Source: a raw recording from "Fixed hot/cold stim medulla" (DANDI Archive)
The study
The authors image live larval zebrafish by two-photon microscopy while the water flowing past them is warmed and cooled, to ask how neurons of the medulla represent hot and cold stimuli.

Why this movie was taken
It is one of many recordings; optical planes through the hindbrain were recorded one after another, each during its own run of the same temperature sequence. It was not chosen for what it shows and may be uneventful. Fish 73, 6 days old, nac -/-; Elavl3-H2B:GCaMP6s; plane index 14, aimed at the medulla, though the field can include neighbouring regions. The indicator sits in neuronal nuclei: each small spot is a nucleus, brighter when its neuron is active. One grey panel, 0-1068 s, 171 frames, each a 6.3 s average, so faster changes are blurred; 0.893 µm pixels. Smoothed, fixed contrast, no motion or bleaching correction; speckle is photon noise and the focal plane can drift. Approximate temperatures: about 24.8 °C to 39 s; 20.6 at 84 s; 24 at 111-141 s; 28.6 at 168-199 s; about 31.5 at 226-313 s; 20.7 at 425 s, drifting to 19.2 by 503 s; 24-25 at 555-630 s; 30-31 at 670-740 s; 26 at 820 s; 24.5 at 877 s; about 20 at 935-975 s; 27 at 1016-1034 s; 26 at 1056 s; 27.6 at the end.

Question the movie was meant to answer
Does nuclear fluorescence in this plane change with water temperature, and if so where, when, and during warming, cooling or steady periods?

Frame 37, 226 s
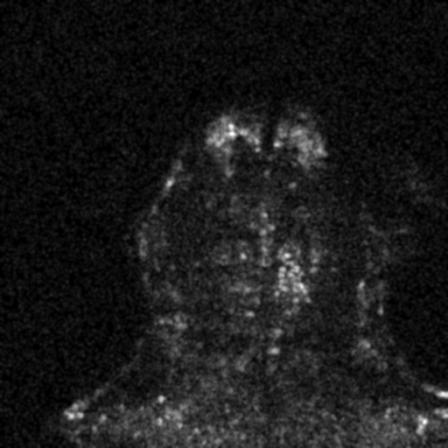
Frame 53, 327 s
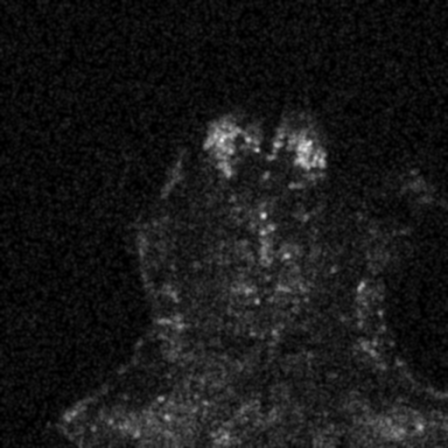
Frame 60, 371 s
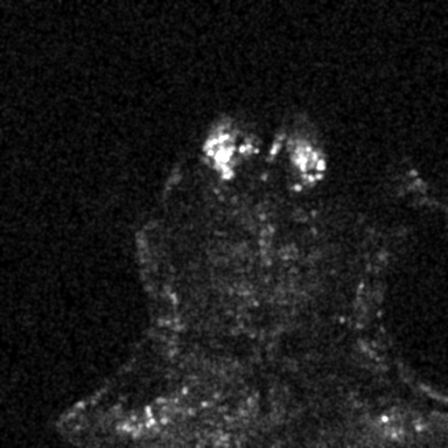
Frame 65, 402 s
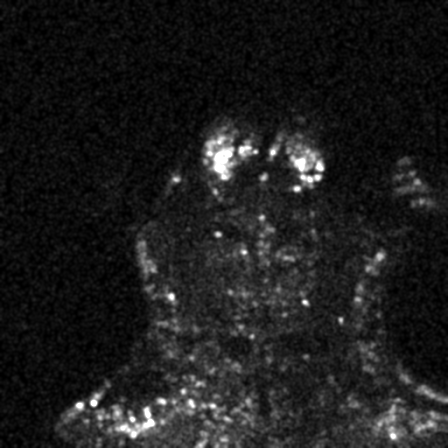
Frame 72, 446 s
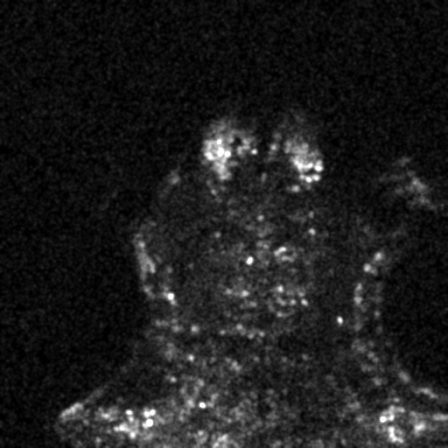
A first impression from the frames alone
The same one-sided patch fires as an all-or-none burst three times, twice at the top of a heat ramp. The dense patch lights at 226 s, 314 s (per the notes) and 672 s, each time mostly on the same side and largely over within one or two averaged frames. The 226 and 672 s images show almost the same shape. Hot water persists long after each heat burst, so temperature level is not what is encoded. A fixed side across seven minutes suggests a lateralised motor or decision population that heat tips over threshold. Bursts at other depths in mild water argue against a dedicated heat circuit.

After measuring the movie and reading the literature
Heat peak fires one side of a fish's hindbrain
In one young zebrafish, a group of neurons on one side of the hindbrain fired briefly as the first strong warming peaked in four of four recordings, always on the same side, but the second warming did this in only one of the four.

What cannot be tested here comes first: no tail record, no atlas registration, no rig geometry, and only one fish at this depth. Cause and mechanism are therefore open.

What is seen. As the first strong warming of this larval zebrafish ended at 31.6 C, a compact group of nuclei right of the hindbrain midline lit together and was nearly dark again one 6 s frame later. The group lit again as cooling began at 314 s and at the end of a second ramp at 672 s. The patch rose 20-24 robust SD, the mirror 4-11. Maps at the two heat peaks match at r=0.84 against a random 99th percentile of 0.44.

The best support is replication. Every plane had its own run of the temperature sequence, and in 4 of 4 planes the right side fired at the first heat peak, between 220 and 232 s. Shifting the traces at random gives such agreement at any shared time in 0.15% of trials; the result holds as dF/F and for three box sizes.

What speaks against a simple heat command: the second heat peak gives a full burst in 1 of 4 planes, the cooling onset in 2 of 4 (one weak), steady heat gives none, and two other fish at other depths show none. 'All-or-none' fails, because a subset brightens in a graded way beforehand. Cold bursts lean left or are even, but weakly once normalised, and one cold frame leans right, so a heat-right, cold-left rule is only a lead.

Could the data handling make it? Averaging 15 frames may merge several bouts and hide short movement, and landmark correlation does dip, most in plane 15. A focus jump is not fully excluded, since planes 12 and 13 were not available. Yet the most displaced frames show no patch, no sampled plane has a one-sided structure at rest, and forerunners use some of the same cells.

Inference: a turn or struggle premotor group with a side preference in this fish. The nearest paper opened, PMC4841782, describes hindbrain cells tuned to turns toward their own side in spontaneous swimming; PMC10171858 adds temperature effects on that circuit. What is left as new is narrow: a one-sided burst locked to the first heat peak, same side in four runs of one fish. Uneven flow or tilted mounting could still fix the side. The record reports no results, and the authors' paper was not found.

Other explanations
1. Focus jump or roll bringing a bright group into view. For: one-frame events, dips in landmark correlation (largest in z15 frame 36, 0.84), paired bright and dark changes in the lobes. Against: graded forerunners in part of the same cells, residual pattern in the next frame for 2 of 3 events (r=0.42 and 0.74, but -0.02 for 37 to 38), no one-sided resting structure in the four planes opened, no patch in the most displaced frames. Planes 12 and 13 were not available. About 10% as main cause.
2. Warm water or a flow jolt reaching one flank first. For: fixed side, times at ramp or valve transitions. Against: other ramp ends such as 168 s give little, and the same second ramp fails in 3 of 4 planes. Not excluded; about 15%.
3. Tilted mounting, so left counterparts lie at unsampled depth. For: unknown tilt; index 12-13 unseen. Against: left cells light at 314 s and in the cold. About 10%.
4. Dedicated heat sensor for the whole patch. Against: silent during steady heat, fires at cooling onset, usually misses the second ramp. Under 5%; the small graded subset may be thermosensory.
5. Spontaneous left-right rhythm. Against: the shift test above. About 5%.

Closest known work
Nearest opened: PMC4841782 (passages). Anterior hindbrain turning region, rhombomere 4-6 cells and reticulospinal neighbours tuned mostly to turns toward their own side. Same: one-sided medial hindbrain activity, nuclear indicator. Differs: spontaneous fictive swimming, no heat ramps. What is left as new: a one-sided burst locked to the first heat peak, same side in 4 of 4 runs of one fish.
PMC10171858 (opened): temperature changes the persistence of left-right turning-region activity. Differs: spontaneous alternation at set temperatures.
PMC3752323 (opened): ventromedial spinal projection neurons graded with turn strength toward their own side. Differs: visual and spontaneous swims.
PMC8685292 (opened): stable individual left or right preference, altered by rearing temperature. Differs: light-search behaviour, no hindbrain imaging in the passages read.
PMC12151342 (opened): temperature and swim coupling, behaviour and model. No lateralised burst in the passages read.
PMC5985529: not in the open collection, not read.

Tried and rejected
In-plane displacement as the cause: rejected. Neighbouring-plane content: burst map matches no resting plane, but only indices 10, 11, 14 and 15 could be tested. Decay as proof of calcium: nominal 4-9 s, too coarse at 6.3 s per frame. 'All-or-none' and 'heat each time': rejected. Fixed brightness difference: rejected for the heat bursts, unchanged as dF/F. Box choice: three widths agree for the heat bursts. 'Never right in the cold': rejected by z14 frame 70. Other fish: depth and field differ, weak evidence either way. Averaging and excerpting: 15-frame averages can merge several bouts into one 'burst' and shorten its apparent onset, and may hide sub-second motion, but cannot make the same side in four runs; smoothing (1.3 px) and fixed contrast are the same for both sides; nearly the whole recording is shown (raw frames 1-2565 of 2576).

